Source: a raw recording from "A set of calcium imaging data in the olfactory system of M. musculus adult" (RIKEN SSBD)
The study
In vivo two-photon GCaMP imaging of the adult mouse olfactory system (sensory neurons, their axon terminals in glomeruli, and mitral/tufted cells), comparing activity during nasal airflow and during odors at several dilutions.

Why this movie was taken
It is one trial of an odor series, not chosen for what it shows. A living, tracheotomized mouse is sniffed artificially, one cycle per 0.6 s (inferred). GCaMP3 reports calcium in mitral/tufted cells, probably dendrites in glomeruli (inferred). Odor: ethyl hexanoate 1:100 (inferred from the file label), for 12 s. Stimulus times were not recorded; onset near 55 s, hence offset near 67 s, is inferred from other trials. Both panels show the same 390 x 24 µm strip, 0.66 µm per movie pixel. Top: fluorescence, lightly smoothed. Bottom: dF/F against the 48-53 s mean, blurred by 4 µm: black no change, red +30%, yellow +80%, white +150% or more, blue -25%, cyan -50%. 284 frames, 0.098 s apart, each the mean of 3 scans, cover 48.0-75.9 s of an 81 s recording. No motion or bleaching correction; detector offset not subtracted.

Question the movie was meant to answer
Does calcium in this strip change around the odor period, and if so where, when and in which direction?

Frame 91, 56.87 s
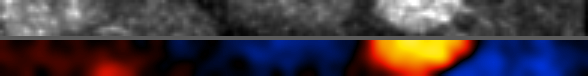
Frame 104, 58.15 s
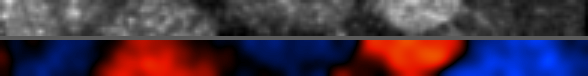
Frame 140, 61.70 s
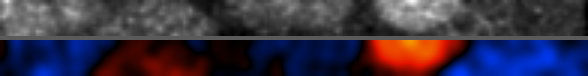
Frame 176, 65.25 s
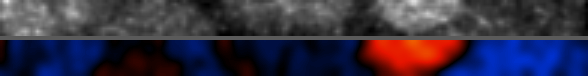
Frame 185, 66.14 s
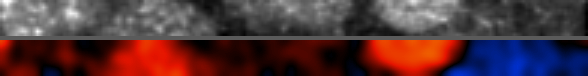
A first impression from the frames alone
A small excitation flips to about 12 s of suppression, and the sniff rhythm is lost with it. Seen: calcium rises with the first two odor sniffs (to about 18% at 56.0 s), crosses baseline near 56.3 s, stays 15-20% low and almost stops pulsing until about 68 s. It does not ease when the neighbouring strongest patch slumps near 59-60 s and 63.4 s. Established: suppressed tufts are common in the bulb and can reflect less glutamate input or interneuron inhibition. Inference: losing both the mean and the pulses looks more like withdrawn airflow drive, or clamping inhibition, than subtraction from an intact rhythm. It does not follow the strongest neighbour moment by moment. The notes report the same timing in three other trials.

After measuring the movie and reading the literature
Odor briefly excites, then quiets, one bulb patch
In one patch of a mouse olfactory bulb, an odor raises calcium for about two sniffs, then holds it below resting level and shrinks its sniff-by-sniff pulses to about a third, in all 4 of 4 trials opened of the same patch; why this happens was not tested.

First, what could not be tested. No airflow-only trial, input imaging, inhibition block or z-stack was available, so the cause is open. The claim covers one patch in one field, 4 of 4 trials of one odor.

Before odor, the patch at the far right pulses with each artificial sniff, 131-140 degrees out of step with the left glomerulus. At odor it rises for about two sniffs, to +19% in the main trial, crosses baseline at 56.36 s, averages -16%, half-recovers at 68.5 s and overshoots to +15%. The other trials cross at 56.16 s with plateaus of -17 to -19%. The effect is present in all 48 tiles tested.

The rhythm shrinks with the mean but is not lost. Absolute amplitude falls to 0.30-0.38 of baseline; 20 of 20 short windows during suppression lie below all 16 pre-odor windows, while three other regions keep or increase their pulses. Yet pulses partly regrow while the mean stays low, in all 4 trials. Relative to the mean they are about 0.5-0.7 of baseline if the darkest tissue is zero (calculated). A calcium-independent fluorescence floor could make that loss purely proportional. What remains is phase-shifted and fades away from the bright glomerulus in 4 of 4 trials, so part of it is probably stray light.

Averaging, blur and normalisation treat all periods alike and cannot produce a fall in one patch only. In-plane movement at onset was at most 0.3 pixel in the main trial, up to 0.8 in others; axial movement is unmeasured.

For mechanism, a linear subtraction from an intact rhythm is excluded. Suppression proportional to the visible neighbour is excluded above about a quarter of the effect: injecting that much coupling gives correlations of -0.54 to -0.85, against measured 0.06, -0.38, -0.28 and 0.09. Two trials do lean negative. Saturated inhibition, or sources outside the narrow strip, would pass unnoticed. The left glomerulus shows low mean with weak pulses just after odor offset, 4 of 4. I prefer reduced excitatory drive (about 0.50) over dendritic inhibition (about 0.32). Against it: mean and pulses dissociate late in the odor, and pulses do not grow with the mean during rebound.

The nearest opened paper, PMC8059884, already reports suppressive and biphasic M/T glomeruli and mostly matching glutamate suppression, though in anesthetized mice calcium suppression was the more frequent. What is left is the measured joint fall of baseline sniff pulses and mean over a 12 s odor. The probable source, Iwata et al. 2017, could not be opened and may show it. Ten searches are a thin basis for novelty, so I file a reproducible new case of a known kind.

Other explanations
1. Inhibition of the M/T dendrites (shunting, clamping or subtraction to a floor), about 0.32. For: onset after about two sniffs, excited neighbour, rebound, weak negative correlations in 2 of 4 trials. Against: graded coupling to the visible neighbour is excluded above about a quarter of the effect. Saturated inhibition, or sources outside this 24 µm strip, escape the test entirely.

2. Indicator nonlinearity or a calcium-independent fluorescence floor hiding an intact or proportionally scaled rhythm, about 0.10. For: a floor of 18-25 units would make relative pulses equal. Against: pulses regrow at low mean, and do not grow with the mean in rebound.

3. Motion, focus, bleaching or display scaling, about 0.04. Against: a single patch in 4 of 4 trials, all 48 tiles, recovery with overshoot. For: shifts up to 0.8 px at onset in the other trials and unmeasured axial motion.

4. Sniff pump stopped, about 0.01: three other regions still pulse.

5. Early rise is only stray light, about 0.05: it shows no consistent gradient away from the strong glomerulus, and the middle region is at -5 to -6% at that time in 4 of 4 trials. Stray light is, however, a likely part of the residual pulses during suppression.

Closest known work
PMC8059884 (opened), nearest. Same: M/T dendrites in glomeruli, multi-sniff odor, suppressive (7.2%) and biphasic (3.5%) glutamate responses among glomerulus-odor pairs, suppressed calcium mostly with suppressed glutamate, read as reduced drive; respiration coupling that varies by glomerulus and odor. Differs: other indicators, 3-4 s odor. Left as new: a measured fall of the baseline sniff pulses together with the mean over a 12 s odor, in one patch; not found in the passages read.

PMC6597857 (opened, passages). Same: artificial inhalation, M/T calcium, inhalation-linked suppression; cites reports that about a third of M/T cells are suppressed by odor. Differs: 0.25 Hz inhalation, somata, suppression rare.

PMC7335155 (opened, passages): antagonism and inhibitory responses in sensory neurons. Differs: input, mainly mixtures.

PMC7378796 (opened, passages): sniff-locking of sensory and M/T neurons; no matching suppression in the passages read.

PMC13116878 (opened, passages): basal glomerular activity partly airflow-driven, allowing graded decreases. Differs: awake, other indicator.

PMC3610170 (opened, passages): M/T dynamics anesthetized versus awake; nothing matching in the passages read.

PMC4585128 and PMC11908152 (not opened, search abstracts only): habituation from reduced peripheral input; normalization models.

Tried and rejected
Motion as the cause of the flip; in-plane only. Repeated frames or clipping. Pump failure. Detector offset as full explanation, because the needed offset exceeds the darkest tissue; a calcium-independent fluorescence floor is not excluded.

A two-source fit of the residual rhythm gave unstable shares (own 0.26-0.65, leak 0.21-0.52) and is not used; the distance gradient in a check replaces it. A true residual phase shift is set aside as the lead reading for that reason.

Graded coupling to the strong neighbour was rejected with a positive control by injection.

The colour decoding in a check overstated negative dF/F (about -20% instead of -16%); later values are corrected. Gray-panel percentages (-36%) are inflated by the display black level.

Excerpting and averaging: averaging three scans and blurring by 4 µm treat all epochs alike and keep about six samples per sniff, so they cannot create a fall in only one patch and period; blur and optical spread can mix neighbours at the patch edge. The strip is 24 µm high, so sources of inhibition outside it are unseen. Baseline normalisation of dF/F cannot make the effect, since gray-panel pulses show it.

